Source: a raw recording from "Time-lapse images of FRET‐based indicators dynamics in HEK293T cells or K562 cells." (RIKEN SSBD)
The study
Clustered protocadherins are cell-surface adhesion proteins involved in neuronal self-recognition. Two separately transfected populations of live human HEK293T cells were mixed and imaged 24 h later (Olympus FV1000 confocal, 60x). One expresses mouse protocadherin γB2 with the donor mTurquoise2 in extracellular domain EC1, the other γB2 with the acceptor Venus in EC5; both lack the intracellular domain. The collection compares original with optimized linkers, and matched with mismatched protocadherin pairs.

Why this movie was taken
It is one of several recordings of the matched γB2 pair with original (pre-optimization) linkers. Each is a close-up of one donor-acceptor cell contact. Top, cyan: donor (405 nm excitation). Bottom, yellow: acceptor excited directly at 515 nm, not a FRET channel. Both show the same 27.6 x 7.2 µm field, one plane, 0.046 µm per displayed pixel. There are 60 frames, about 1.04 s apart, 0 to 61.5 s. Between frame 10 (9.4 s) and frame 11 (10.5 s), a brief full-power 515 nm pulse was aimed at an undrawn 2.8 µm circle, about 61% from the left and 48% from the top of each panel, to bleach Venus. Donor brightening there would indicate FRET. Images are lightly smoothed, with fixed contrast per channel and no drift or fading correction. Temperature is unknown.

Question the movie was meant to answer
Does donor signal at the targeted spot change after the pulse, and how do both channels behave there and elsewhere over the minute?

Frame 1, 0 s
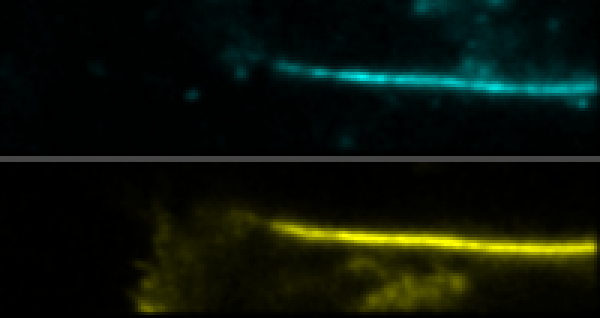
Two HEK293T cells meet here, and their γB2 protocadherins are bridging the gap between them. In structural work on clustered protocadherins, matched partners bind head to tail through EC1-EC4, so EC1 of one molecule lies near EC4 of the other. Cis pairing through the membrane-proximal domains can then link these trans pairs into a zipper-like array. The mTurquoise2 on one cell's EC1 should therefore sit close to the Venus on its partner's EC5, perhaps close enough for FRET. Destroying Venus locally would then release quenched donor, making it brighter.

Before the pulse, both proteins are concentrated in one narrow, continuous band running the length of the junction, with donor and acceptor ending at about the same place. The Venus cell's body lies on the lower side, and its free, ragged edge beyond the junction is much dimmer than the contact, which fits γB2 being gathered where it finds a matching partner. A patchy Venus pool inside that cell is probably protein in secretory or endocytic membranes. The donor cell shows fainter diffuse signal and puncta on the opposite side; a few donor puncta beyond the junction may be vesicles or fragments. Overlap at this resolution shows shared contact, not FRET.

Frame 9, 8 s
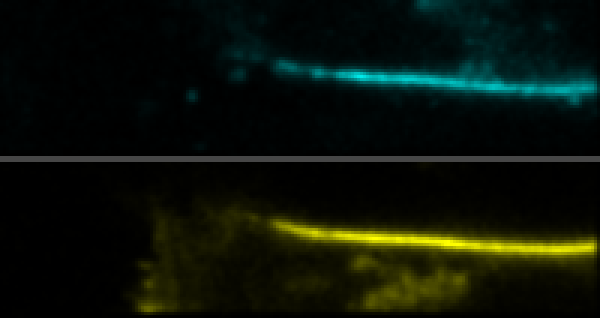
The γB2 junction holds steady over these eight seconds, so this is the baseline for judging the pulse. The donor and acceptor bands keep their course, length and endpoint, as expected if trans-bound γB2 is held in a stable array, although individual molecules could still exchange unseen. Donor signal along the band stays within about 2%, while Venus falls by about 5%, probably from mild bleaching by the repeated scans; a donor rise of more than a few percent should therefore stand out.

Small donor-bearing structures are more active. One punctum on the Venus cell's side of the contact stays just off the band until about 4 s, then stretches and settles against it. It may be a small donor-cell protrusion or a vesicle carrying donor protein. Another spot lies nearly 3 µm inside the Venus cell's outline for the first 2 s, sharpens while shifting toward the free end, then vanishes by about 4 s, as a mobile vesicle crossing the focal plane would. Farther out, a faint punctum drifts nearly 3 µm toward the Venus cell's free edge while dimming, perhaps a loose vesicle or fragment leaving focus, while a brighter neighbour stays put and is probably attached.

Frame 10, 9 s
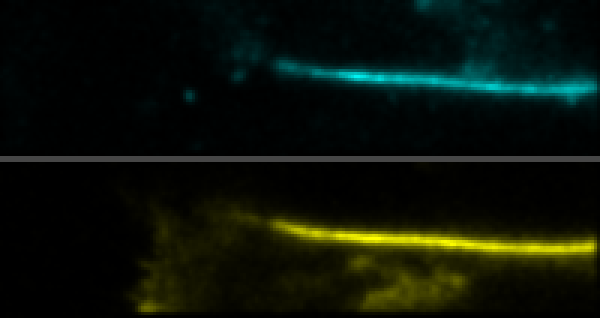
The γB2 junction is unchanged in this last frame before the pulse, so the contact enters the bleaching step with both partners in place. Donor and acceptor bands keep the same path and endpoint, and the small brightness differences along them are no larger than frame-to-frame flicker. The donor-bearing punctum that settled against the junction is still there, which favours attachment over chance passage.

The stretch about to be targeted carries continuous, strong Venus and one of the brighter parts of the mTurquoise2 band, so Venus loss and any donor unquenching should both be readable there. The rest of the junction serves as an internal control for donor fading. The circle should also reach the upper edge of the Venus cell's internal pool; because that protein is probably not trans-bound to the neighbour's donor, its bleaching would say little about FRET.

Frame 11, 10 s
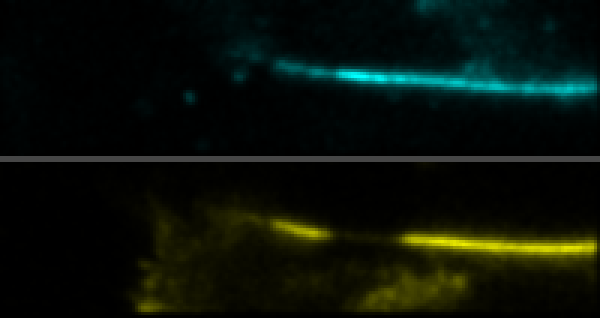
The pulse has destroyed about 90% of the Venus signal on γB2 along roughly 3.6 µm of the junction, and the donor facing that stretch now shines about 14% brighter. This is the change expected if mTurquoise2 had been passing energy to Venus across the contact. The gain is spread along the whole bleached stretch, while the flanking band changes by only about 1%, so a general change in excitation or focus is unlikely. Before the pulse this stretch was no brighter than the band beyond it, so the contrast is new. The uninterrupted donor band shows that the adhesion itself is intact: Venus has gone dark, but γB2 has probably not left.

The gap's edges are still steep, so little unbleached γB2 has spread in from the sides so far, as expected for trans-bound protein. The pulse also dimmed a Venus spot just inside the cell to about a fifth, yet no donor-channel signal appears there, which argues against bleached Venus turning into a cyan-emitting product. It does not exclude direct photoactivation of the donor: in other work, yellow excitation alone brightened CFP by 10-15%, and the effect was also seen with Cerulean (PMC3072413).

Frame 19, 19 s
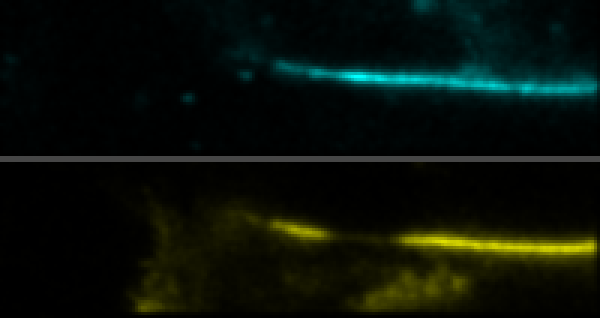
The γB2 array is staying in place: nine seconds after the pulse, hardly any unbleached Venus has moved into the dark stretch. Its edges are nearly as steep as at first, and only a thin residual line crosses it, which rose by 2-3% of the original Venus signal within about 4 s and then levelled off; part of that line may be donor light spilling into the Venus channel. Membrane proteins diffusing freely at typical rates would blur such edges by about a micrometre in this time. The γB2 here is therefore probably held by trans binding and cis links, with little exchange. Because these proteins lack the intracellular domain, anchoring through that domain cannot explain the hold; in another study in HEK293 cells, the related γB4 without that domain formed an ordered array between cells (PMC11830823).

The donor facing the gap remains the brightest part of its band, still about 11% above its pre-pulse level, so the gain was not a one-frame fluctuation. It has slipped a little while the flanking donor holds at its earlier level and the Venus on either side dims by several percent. Donor bleaching by scanning could be masked in the flanks, where gradual Venus loss would also release some donor. With so little Venus returning, renewed quenching is a weaker explanation.

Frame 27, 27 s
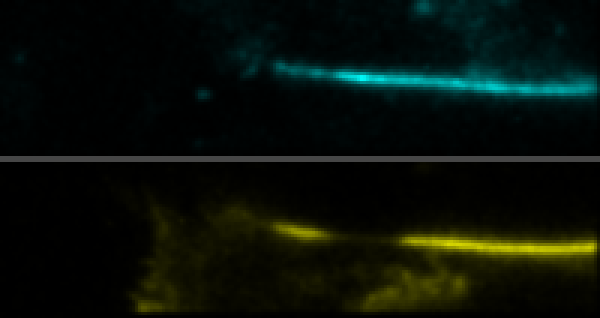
The γB2 array is still exchanging few molecules: 17 s after the pulse, the Venus gap keeps its core and its width at half depth, 3.6-3.9 µm, with no visible refilling. The edge nearer the free end is as steep as before, but the opposite edge has softened, widening from about 0.8 to 1.4 µm, so a little local mixing or slow movement of molecules probably occurs there. A freely diffusing membrane protein would probably have filled much of the gap by now, so trans binding and cis links remain the likely hold. The lack of recovery also means that few fresh acceptors are available to quench the donor again.

Donor facing the gap is still the brightest part of its band, about 11% above its pre-pulse level. Its flanks have not changed measurably, while the unbleached Venus away from the gap has faded by about a tenth.

Donor-bearing structures beyond the junction are livelier. One punctum shifts about 1 µm toward the contact between 20 and 22 s, then slips partly back, as a tethered protrusion or loosely held vesicle might. Another, beside the free end, stretches and shifts toward the donor cell, perhaps on a moving protrusion. The junction itself does not follow them.

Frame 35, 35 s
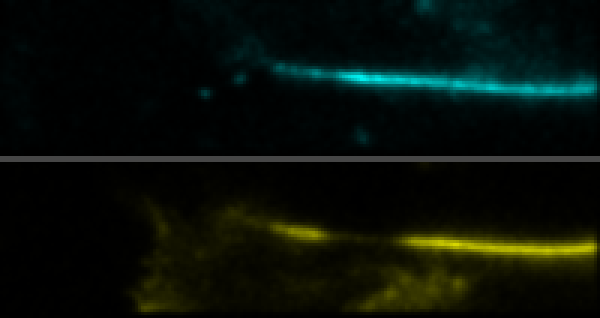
The γB2 array still shows almost no exchange 25 s after the pulse. The Venus gap keeps its width and its dark core, with the edge nearer the free end still steep and the other one slightly blurred, which continues to favour molecules held by trans and cis contacts over freely diffusing protein. Donor facing the gap remains the brightest part of its band, about 10% above its pre-pulse level while the flanks are unchanged, so the modest gain consistent with FRET persists while few fresh acceptors arrive.

Membranes around the array keep moving. Beside the free end, a donor punctum becomes distinct from the fuzzy donor-cell edge and shifts about 0.6 µm outward, perhaps the tip of a protrusion or a vesicle still tethered to it. A donor-bearing spot appears at about 34 s within the Venus cell's outline, nearly 3 µm from the contact and near the edge of its internal pool, less than 1 µm from where a similar spot was seen in the first frames. It could be donor protein taken up by the Venus cell, a donor-cell protrusion above or below it, or an autofluorescent vesicle. Because it brightens over about 2 s with no visible track from the junction, movement into the focal plane is most likely.

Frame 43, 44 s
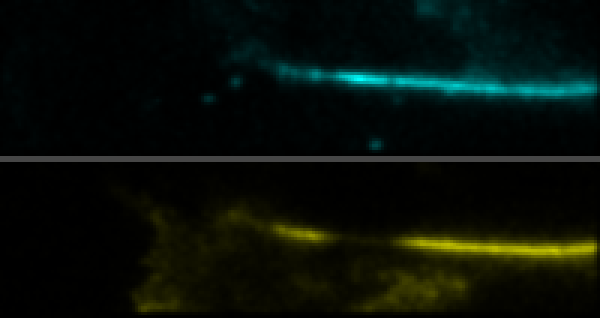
The donor-bearing spot inside the Venus cell's outline is now travelling, which makes a mobile compartment the more likely reading. It hardly moves until about 40 s, then shifts roughly 0.6 µm by 44 s, mostly parallel to the contact and away from the junction's free end, and only slightly deeper into the cell, becoming rounder, brighter and more compact. This fits an endosome or lysosome, perhaps carrying internalised donor protein or autofluorescent material, being moved slowly along the cytoskeleton. A donor-cell protrusion over or under the Venus cell is still possible. The sharpening supports the earlier idea that it entered the focal plane. A second, much fainter donor spot lies just off the junction on the Venus side without clearly travelling, so it gives no evidence of uptake.

The γB2 array does not share this motion. At 34 s after the pulse, the Venus gap still shows no refilling beyond flicker. The donor opposite it remains brightest, but its gain over the pre-pulse level has shrunk to about 6%. The flanking donor still holds its early level, although unbleached Venus away from the gap has lost nearly a fifth. The lost gain therefore probably reflects donor bleaching that the flanks partly hide as their own Venus disappears, rather than returning acceptor.

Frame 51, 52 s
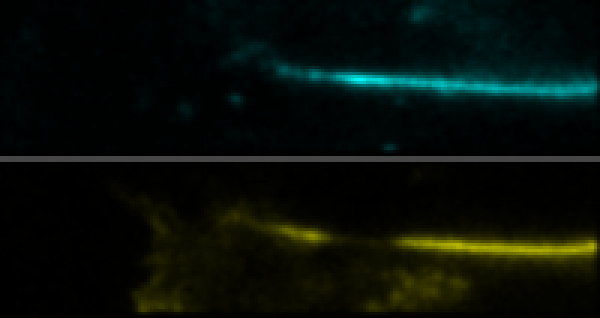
Donor-bearing structures over the Venus cell are moving independently, which favours small vesicles or flexible protrusion tips over a shared shift of the cells. The spot deep in the Venus cell creeps until about 48 s, then speeds up, covering roughly 0.6 µm in all, now nearly parallel to the contact. That fits cytoskeletal transport, though its dimming is uninformative because it is reaching the field edge.

Near the junction's free end, the inner punctum moves about 0.8 µm farther over the Venus cell, mostly between 45 and 51 s. Its neighbour stays nearly in place, then shifts abruptly between 49 and 51 s toward that cell's free edge, blurring as if leaving focus. No visible link joins the inner one to the donor cell, weakening the tethered reading.

The γB2 array stays put: 42 s after the pulse, the Venus gap remains unfilled and the donor opposite it brightest, consistent with slow exchange and persistent unquenching.

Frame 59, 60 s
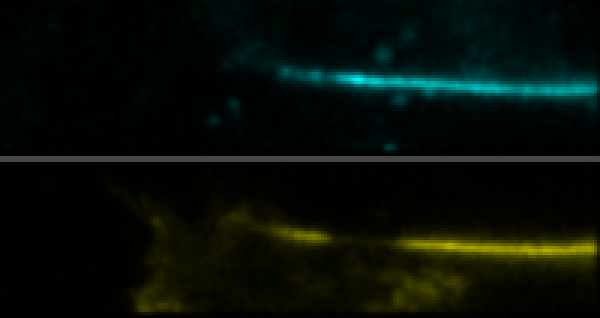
Donor-bearing membranes are moving on both sides of the contact while the γB2 array itself stays fixed. Inside the donor cell, a compartment travels about 2.4 µm toward the junction in 8 s, is stretched from about 54 s, and resolves by 60 s into a leading spot and a lagging one. The pace suits motor-driven transport; the separation could be fission or two overlapping vesicles parting. The leader's centre is still about 1 µm from the contact, so delivery is not shown.

On the Venus side, a donor bulge that was already on the junction splits at about 55 s. One part slides nearly 2 µm along the contact toward the free end and reaches the faint off-junction spot at about 58 s, which then stands out clearly; the other part stays on the junction. This makes uptake of donor protein more plausible than before, although a protrusion could look the same. A second bulge, farther along the junction, projects toward the Venus cell from 53 to 55 s and then shrinks back. The deep spot has paused, and the outer free-end punctum swings back toward its neighbour.

Fifty seconds after the pulse, the Venus gap remains unfilled. The donor opposite it is still the brightest part of the band, but now only 1-2% above its pre-pulse level, while the flanks have dropped about 6% below theirs. The difference supports modest FRET across a slowly exchanging adhesion.

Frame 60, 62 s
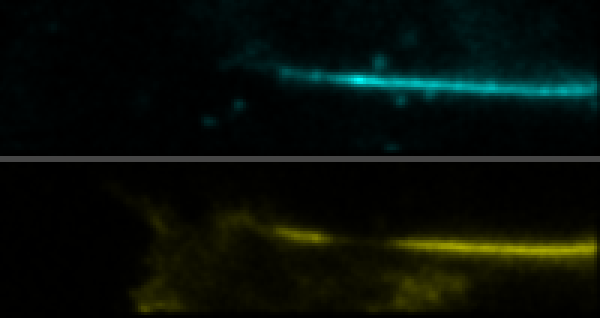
The donor cell's leading compartment continues its steady approach. It advances about 0.4 µm in the last second or so, and its edge now nearly meets the junction. This could be a carrier bringing γB2 to the surface, but no fusion or local donor increase shows delivery. It arrives beside the bleached stretch far too late to explain donor brightening already present at 10 s.

On the Venus side, the two spots next to the contact remain close to it, while the free-end puncta move about 0.4 µm apart, again independently of the junction.

The γB2 array ends much as it was just after the pulse: 51 s on, the Venus gap is still unfilled and the donor opposite it brightest, although the edge away from the free end is softer than at first. Together the frames support modest, local FRET across a slowly exchanging adhesion. The donor's absolute gain has nearly gone by now, so the size of the effect must be read just after the pulse, before fading in both channels distorts it.

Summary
Protocadherin γB2 on two HEK293T cells gathers into a narrow shared band where the cells touch. In structural work, matched γB2 binds head to tail through EC1-EC4 (PMC5106212), which should bring mTurquoise2 on one cell near Venus on the other. Cis contacts can link these pairs into an array. From 0 to 9.4 s, the donor band was steady within about 2% and Venus faded by about 5%. At 10.5 s, the pulse had removed about 90% of the Venus signal from roughly 3.6 µm of junction, and the facing donor brightened by about 14% while its band stayed continuous. The gap remained largely unfilled to 61.5 s, although its edge away from the free end softened from about 17 s after the pulse. This indicates slow exchange, probably because binding holds γB2 in place. The donor gain shrank to about 6% by 44 s and 1-2% by 60 s; the flanking donor held until about 44 s and then fell about 6%, while unbleached Venus away from the gap lost about a quarter. Meanwhile, small donor-bearing structures moved on both sides, including one inside the donor cell that approached the contact after about 52 s.

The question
The movie mostly answers it. Donor at the targeted spot does rise, by about 14% between 9.4 and 10.5 s, along the whole stretch where Venus disappears, while the flanks change by about 1%. Before the pulse this stretch was no brighter than the band beyond it; afterwards it is the brightest part to the end, still about 8% above the flanks relative to the start. That timing and place support FRET across the contact. Venus does not visibly recover, so renewed quenching is unlikely to explain the donor's later decline. Scanning bleaching is simpler, partly masked in the flanks because their own Venus is fading too. A second recording of the same pair behaves alike (donor up about 18%, and lasting), and one with optimized linkers rises about 38%; that larger gain would not be expected from light-driven donor activation alone. The caveat still matters, because yellow excitation by itself brightened CFP by 10-15% in other work (PMC3072413). Donor-only and mismatched-pair controls are needed before quoting an efficiency.

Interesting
1. The array barely exchanges Venus-γB2 over 51 s, despite lacking the intracellular domain. Trans and cis binding could be sufficient to hold it; in HEK293 cells, γB4 without that domain forms an ordered zigzag array (PMC11830823). I am fairly sure exchange is slow, but less sure why, and the softened edge suggests it is not zero. Comparing recovery at non-contact membrane, in mismatched pairs and in cis-interface mutants would test this.

2. Donor spots travel over the Venus cell, and one bulge on the junction splits at about 55 s, sending a part nearly 2 µm along it to a spot just off the contact. They could be donor protein pulled into the neighbour, but no clear matching Venus spots accompany them, as would be expected if whole trans complexes were internalised and Venus survived. Uptake is a weak possibility; protrusions or autofluorescence could look similar. Z-stacks with membrane markers, endocytosis block and untransfected neighbours would help.

3. A thin process at the Venus cell's free edge, pointing toward the donor cell's side, is faintly present from the start and becomes more than twice as bright relative to the cell by about 50 s, while its reach hardly changes and the junction stays put. It may be a filopodium or retraction fibre settling into focus or gaining membrane, rather than one growing out. I am fairly sure it was there early, not of its role. Actin labelling, z-stacks and longer imaging could distinguish these.

